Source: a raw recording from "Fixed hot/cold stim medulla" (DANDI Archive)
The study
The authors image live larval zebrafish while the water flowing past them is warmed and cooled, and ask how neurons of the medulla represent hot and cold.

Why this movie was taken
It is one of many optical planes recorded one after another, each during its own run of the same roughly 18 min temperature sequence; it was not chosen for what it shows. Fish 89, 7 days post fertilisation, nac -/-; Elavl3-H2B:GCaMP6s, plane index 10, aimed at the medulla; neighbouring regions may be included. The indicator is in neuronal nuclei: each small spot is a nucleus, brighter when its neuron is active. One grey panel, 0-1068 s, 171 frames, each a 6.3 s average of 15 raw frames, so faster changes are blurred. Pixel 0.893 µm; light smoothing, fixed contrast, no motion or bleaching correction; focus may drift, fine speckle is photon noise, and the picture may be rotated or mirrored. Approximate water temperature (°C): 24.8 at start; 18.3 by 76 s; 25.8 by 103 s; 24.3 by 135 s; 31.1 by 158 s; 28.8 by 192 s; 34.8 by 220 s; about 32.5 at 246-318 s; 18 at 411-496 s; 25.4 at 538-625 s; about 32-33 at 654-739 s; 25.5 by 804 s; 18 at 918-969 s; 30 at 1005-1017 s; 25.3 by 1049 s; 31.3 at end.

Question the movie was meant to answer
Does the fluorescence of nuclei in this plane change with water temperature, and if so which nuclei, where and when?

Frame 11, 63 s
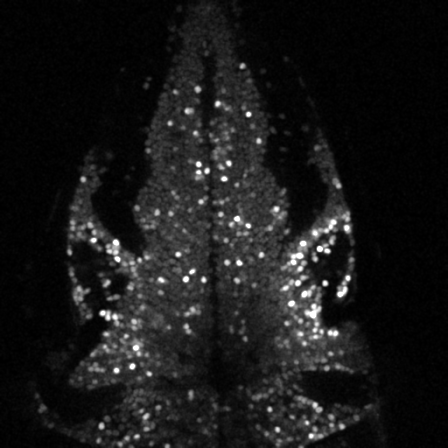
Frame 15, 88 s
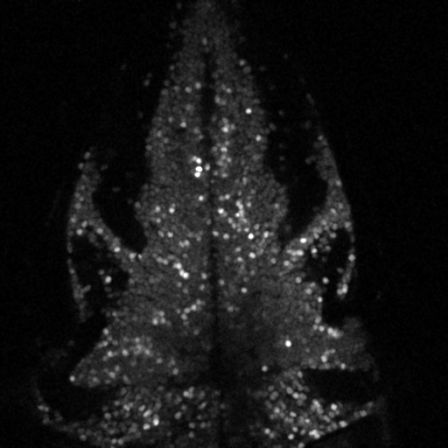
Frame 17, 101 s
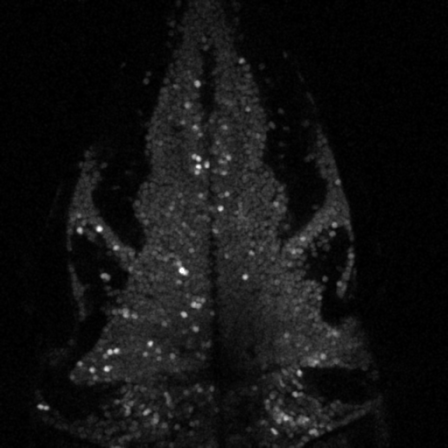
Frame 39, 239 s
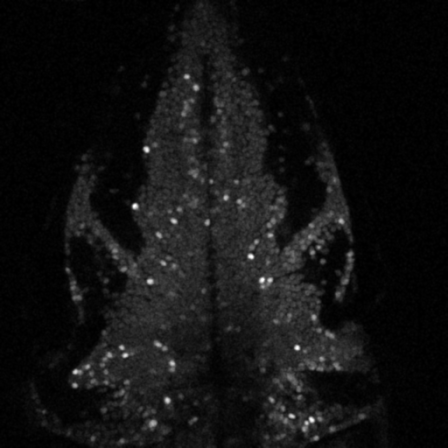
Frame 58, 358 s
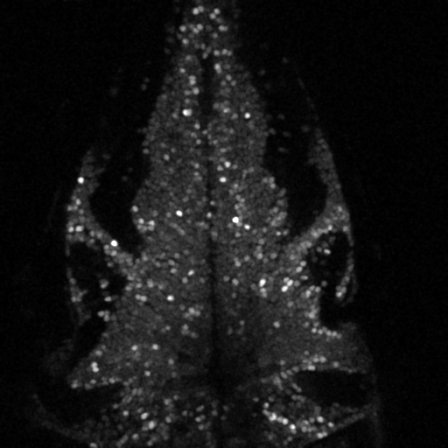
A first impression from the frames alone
Cooling recruits the hindbrain from lateral to medial, in the same order in all three coolings. In the frames, wing and lateral hindbrain nuclei are already bright (57-63, 383, 905-911 s) before the columns near the midline fill in (about 69, 396-427, 917-924 s). The half-rise lag noted earlier is about 10-15 s and has the same sign each time. That lag is longer than one frame and both groups carry the same indicator, so slow nuclear calcium alone does not obviously explain it. Inference: lateral cells may receive thermosensory afferents first and relay or integrate onto medial cells, or medial cells may need colder water.

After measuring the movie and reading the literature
Side hindbrain leads middle only on average
When the water cools, cells at the sides of a young zebrafish's hindbrain brighten on average a few seconds before those near the midline, but the two groups overlap widely and the difference cannot be separated from head-to-tail position, so this is not a shown sweep from side to middle.

Cooling strongly recruits nuclei through the hindbrain of this larva. The first reader saw the sides light up before the columns beside the midline. For whole regions that is right in 3 of 3 coolings: mean half-rise is 51 vs 55, 373 vs 384 and 900 vs 910 s, and bright-nucleus counts agree.

Cell by cell it is not a sequence. Here 135 lateral and 87 medial nuclei overlap almost completely: onset does not correlate with distance from the midline, the mean difference is 0.1 s, and about a quarter of each group is among the earliest quarter. Only 29 of 87 medial cells are later than the lateral median every time, against 35 of 135 lateral cells. The test detects a planted 6.3 s delay here. Strict cold-only selection does recover 9 s in two of three coolings, while taking all cold-rising cells reverses the second cooling.

Across five movies from three fish, the population mean has the sides first in 14 of 15 coolings, but single-nucleus timing is significant in 2 of the 4 other testable movies. Tested on the first and third coolings, the lag excludes zero only in fish 72, and adjustment for head-to-tail position removes that too (0 of 4). The intervals are wide, so a few seconds remain possible.

The cause is not shown. I expected an unequal mixture of response types; that test came out against me. Adjustment leaves 4.0, 2.6, 7.1 and 4.7 s of raw lags of 3.7, 4.8, 8.5 and 4.1 s in the four other movies, and a cooling-rate weight fitted on separate epochs does not differ between side and middle here (p=0.42). A colder medial threshold is unsupported: fitted thresholds do not differ. Switch-off is split: medial later in 9 of 9 coolings of three movies, earlier in 5 of 6 of the other two. A relay needs perturbation or wiring data.

Cells do differ in what they follow. Among those least responsive to mild cooling, 48 of 83 turn on near the same temperature each time; among the most responsive, 68 of 83 turn on at warmer water when cooling starts warm. The kinds are intermingled, and may be a continuum.

The 6.3 s averages cannot create a lag of one sign but blur lags of this size; rigid correction, scatter and slow nuclear indicator add uncertainty. The nearest zebrafish paper opened reports that cooling raises hindbrain calcium; mouse lamina I cold cells show decline in held cold and end-temperature coding. The source paper was not found. What remains is a small spatial bias of uncertain cause.

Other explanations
(1) Lateral-to-medial relay or slow integration, about 10%. For: medial rises slightly late in most means; a residual survives response-type adjustment in plane 11, fish 72 and fish 71. Against: overlap, no time-constant difference (p=0.07-0.82; 0.11-0.37), loss of significance after rostrocaudal adjustment. Needs perturbation or connectivity: cannot be run here.
(2) Medial cells need colder water, about 10%. For: some cells do turn on near a fixed temperature of about 20 °C, and in plane 4 and fish 71 medial falls earlier in 5 of 6 coolings, as a colder threshold predicts. Against: medial falls later in 9 of 9 coolings of this movie, plane 11 and fish 72, though after C1 by only 3-5 s, under one frame; fitted thresholds do not differ in 4 of 4 movies (p=0.17-0.59; 0.18-0.9). A test with varied cooling rate cannot be run.
(3) Unequal mix of response types, about 15%; see above. Type does correlate with onset (rho -0.53 here, -0.21 to -0.49 elsewhere) but partly by construction, since both depend on C2; the held-out version is -0.06 here and only fish 72 shows it (-0.32).
(4) Measurement, about 5%: temperature-linked movement with rigid correction only, scattered light, slow nuclear indicator. Averaging 15 raw frames limits timing but acts on both groups alike. Against: large responses; background subtraction does not matter.

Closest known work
Nearest opened: PMC8996001 (passages), larval zebrafish: gradual cooling causes a calcium surge in pretectum and hindbrain. Same: cooling raises hindbrain calcium. Differs: anaesthetic cooling to about 11 °C; the passages read give no order or response types. PMC8374708 (passages), mouse spinal lamina I projection neurons: strong cold population, decline in held cold, coding of end temperature, and a contrasting report (Ran et al.) of cold cells that follow change. Same: following change versus end temperature. Differs: mouse cord, no mediolateral timing. PMC7607007 (title and opening only): lateral hindbrain somatosensory cells of the pectoral fin; anatomy. PMC6078226 and PMC5007213 were recalled leads, not in the open collection. Left as new: only a small, unexplained lateral lead in region means, and intermingled cold behaviours in larval hindbrain; neither was found in the few papers readable.

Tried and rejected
Mixture of response types as cause: adjusted, then tested on held-out coolings; not supported. All cold-rising nuclei without selection: no lateral lead, C2 reversed. Rostrocaudal order: onset correlates -0.17 to -0.30 in plane 11, plane 4 and fish 72, -0.05 here. Full-recording fits gave higher lateral rate weight at p=0.06, 0.0007, 0.0002 and no difference in plane 4, but this used the onsets it was to explain and did not hold on held-out data. Sustained activity: no significant lateral/medial difference in 5 of 5 (p=0.08-0.78). The planted-delay control worked in 3 of 3 draws here and in plane 11, 2 of 3 in fish 72 and only 1 of 3 in plane 4 (p=0.89, 0.069, 0.045), so the null in plane 4 is uninformative. Model fits failed for fish 71 on missing values, so thresholds, time constants and rostrocaudal adjustment are untested there. Not done: sub-frame deconvolution, non-rigid registration, matching cells between planes 10 and 11.

